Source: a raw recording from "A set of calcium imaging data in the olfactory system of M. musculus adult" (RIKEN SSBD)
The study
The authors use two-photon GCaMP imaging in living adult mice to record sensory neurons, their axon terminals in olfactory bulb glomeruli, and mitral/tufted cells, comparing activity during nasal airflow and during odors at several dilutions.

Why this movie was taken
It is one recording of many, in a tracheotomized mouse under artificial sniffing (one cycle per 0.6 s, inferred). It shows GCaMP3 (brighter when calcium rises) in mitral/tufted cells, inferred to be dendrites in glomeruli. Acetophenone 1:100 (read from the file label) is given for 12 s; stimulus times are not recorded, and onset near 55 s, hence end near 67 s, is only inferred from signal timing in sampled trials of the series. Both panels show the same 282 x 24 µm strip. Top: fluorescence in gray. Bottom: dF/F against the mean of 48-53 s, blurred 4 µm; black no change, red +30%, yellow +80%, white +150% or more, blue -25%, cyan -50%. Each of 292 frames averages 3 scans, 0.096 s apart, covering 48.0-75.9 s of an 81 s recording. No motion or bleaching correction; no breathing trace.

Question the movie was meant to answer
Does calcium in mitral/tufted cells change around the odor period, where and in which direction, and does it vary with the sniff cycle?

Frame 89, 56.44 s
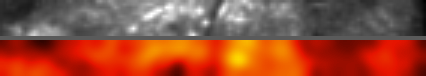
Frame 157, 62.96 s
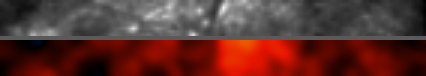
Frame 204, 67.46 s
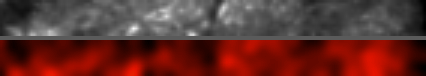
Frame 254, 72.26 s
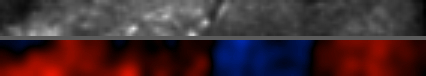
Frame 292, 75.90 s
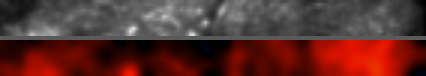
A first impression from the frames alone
The far territory shows a slow post-odor elevation that lasts over 8 s and is as strong late as at odor end. Seen: far-tissue GCaMP3 sinks to roughly +5-15% late in the odor and reaches about +36% at 68.9 s. It eases to about +13% at 72.26 s, then is strong again at 73.50-75.90 s, and its distal patch looks brightest of the sampled post-odor frames at 74.27 s. The band returns to its pre-odor range over the same time. A simple off-burst should decay, so the second high is unexplained. Inference: possible causes are rebound firing, lingering odor in a slow-access part of the nose, a slow intrinsic up-state, or release from inhibition. Release from the band's own inhibition fits poorly, because the band and far tissue rise together after 73 s. Earlier notes say the end-of-odor rise recurs in other trials; the late second high has not been checked there.

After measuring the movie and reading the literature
One glomerulus-like patch stays active after odor ends
In one mouse's smell-processing brain area, one sharply bounded patch of output-cell branches brightens around the time a 12-second odor is thought to end and is still above its pre-odor level about 8 seconds later in 4 of 4 recordings of the same spot, but what causes this was not tested.

Mitral and tufted cells carry the bulb's output; their dendrites fill glomeruli that each receive one type of sensory input. Two tests needed to name the cause could not be run: an odor-free trial and a second odor duration. All movies show one field of one animal. What follows is therefore a description with an inferred explanation.

Seen: the far territory brightens at odor onset, sinks to about +13% late in the acetophenone pulse, and in the main movie averages +24% from 68 s to the end at 75.9 s. In 4 of 4 trials all eight post-odor seconds exceed every pre-odor second (mean gain 15 to 24 points, p=0.002). The mean also exceeds late odor in 4 of 4 (3 to 11 points, p=0.034), while band, left and centre decline. Each trial has a step in the post-odor signal near x=315, for example 3% against 38% in trial 17. Scan averaging, blur, color mapping and saturation do not explain it, and measured drift is about 0.1 um; local axial drift remains possible.

Against the stronger claim, the second high is clear in 2 of 4 trials (late minus dip +9.6, +8.1, +1.5, +2.5; p=0.07). Trials 16 and 20 end near their late-odor level, and cross-trial locking fails in 3 of 4 leave-one-out tests. I read it as slow fluctuation on an elevated state.

The favored cause is a prolonged OFF response, with reservations. The rise begins anywhere from 66.3 to 69.1 s, and in trials 16 and 17 it starts climbing before the inferred end, so a slow delayed onset response is open. Net suppression during odor was not found, even after neuropil subtraction. Lingering odor is also open: sniff ripple after odor does not differ significantly from before or during, although it is smaller relative to the mean signal in 4 of 4 trials. The first reader's doubt about band inhibition is partly right: the two do not seesaw after 68 s, but a contribution at offset cannot be excluded.

The nearest paper opened, PMC13066794, reports post-odor glomeruli in mitral/tufted dendrites lasting seconds, with acetophenone among the odors, in awake mice. What is left as new is one territory showing this under imposed artificial sniffing, where sniff bursts, which can mimic offset responses, are unlikely. The probable source paper was not open, so whether it plots this is unknown.

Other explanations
(a) Lingering odor driving sensitive sensory input. For: plateau-like; the sniff ripple is not abolished and grows in trial 18. Ripple before/during/after odor: 18: 1.7/3.1/3.7; 16: 1.1/3.5/1.5; 17: 2.2/3.1/2.0; 20: 1.5/3.2/1.1%. After versus before p=0.47, after versus during p=0.17: neither is significant, so this is weak evidence. Ripple relative to mean signal is lower after odor in 4 of 4 (0.16, 0.10, 0.10, 0.07 against 0.24, 0.34, 0.24, 0.25), which speaks against sniff-locked input. About 25%.
(b) Sensory neurons inhibited by odor, then rebounding: not testable here. About 10%.
(c) Release from the adjacent band alone. For: similar timing in 18. Against: far starts before the band in 16 and 1.6 s after it in 20; after 68 s the two correlate r=0.44, 0.37, 0.69, -0.11, so no continuing seesaw. About 10%; a contribution at offset remains possible.
(d) Delayed slow response to onset, not to offset: needs another odor duration; supported by the early climb in 16 and 17. About 20% as timing account.
(e) Spontaneous up-state: unlikely for the elevation (4 of 4), plausible for the second high. Cross-trial r=0.28, shift p=0.024, but leaving out 16, 17 or 18 in turn gives p=0.13, 0.12, 0.35; only leaving out 20 keeps it (p=0.003). No dependable clock-locking.
(f) Drift, bleaching, display: under 5%.

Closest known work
Nearest opened: PMC13066794, Conserved post-odor dynamics in mice and locusts: GCaMP6f in mitral/tufted dendrites of glomeruli, acetophenone among the odors; glomeruli activated after odor, anticorrelated with ON glomeruli, lasting several seconds. Same: cell type, compartment, odor, post-odor glomerulus beside ON glomeruli. Differs: awake mice, 5 s odor; here tracheotomized with artificial sniffing and 12 s odor, and the patch also shows an onset signal. What is left as new: one territory in one animal showing this with imposed sniffing.
Patterson 2013 PNAS odor afterimage, PMC3761593: not open; seen only as a citation.
Matsumoto 2009, persistent discharge of mitral cells: cited title only.
PMC3578271 (opened passages): OFF responses in juxtaglomerular neurons whose latency moves with odor duration; transient, a different cell class, and the test that is missing here.
PMC3610170 (opened passages): apparent offset responses in awake mice can come from sniff bursts.
PMC8059884 (opened passages): MT suppression usually matches reduced glutamate input, and some glutamate rises return slowly after odor; supports rivals a and b.
PMC4254087 (abstract only): rat mitral cells burst spontaneously for over 100 s, a source of slow drift.

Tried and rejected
Drift, sharpness and baseline creep and saturation as causes; band-far seesaw after 68 s; a fixed-time second high in all trials (p=0.07; lock fails in 3 of 4 leave-one-out tests); net suppression during late odor (not found for neuropil factors 0-0.7); sniff-driven lingering input (ripple tests not significant, not decisive). Trial 19 could not be opened. Nothing after 75.9 s was available.

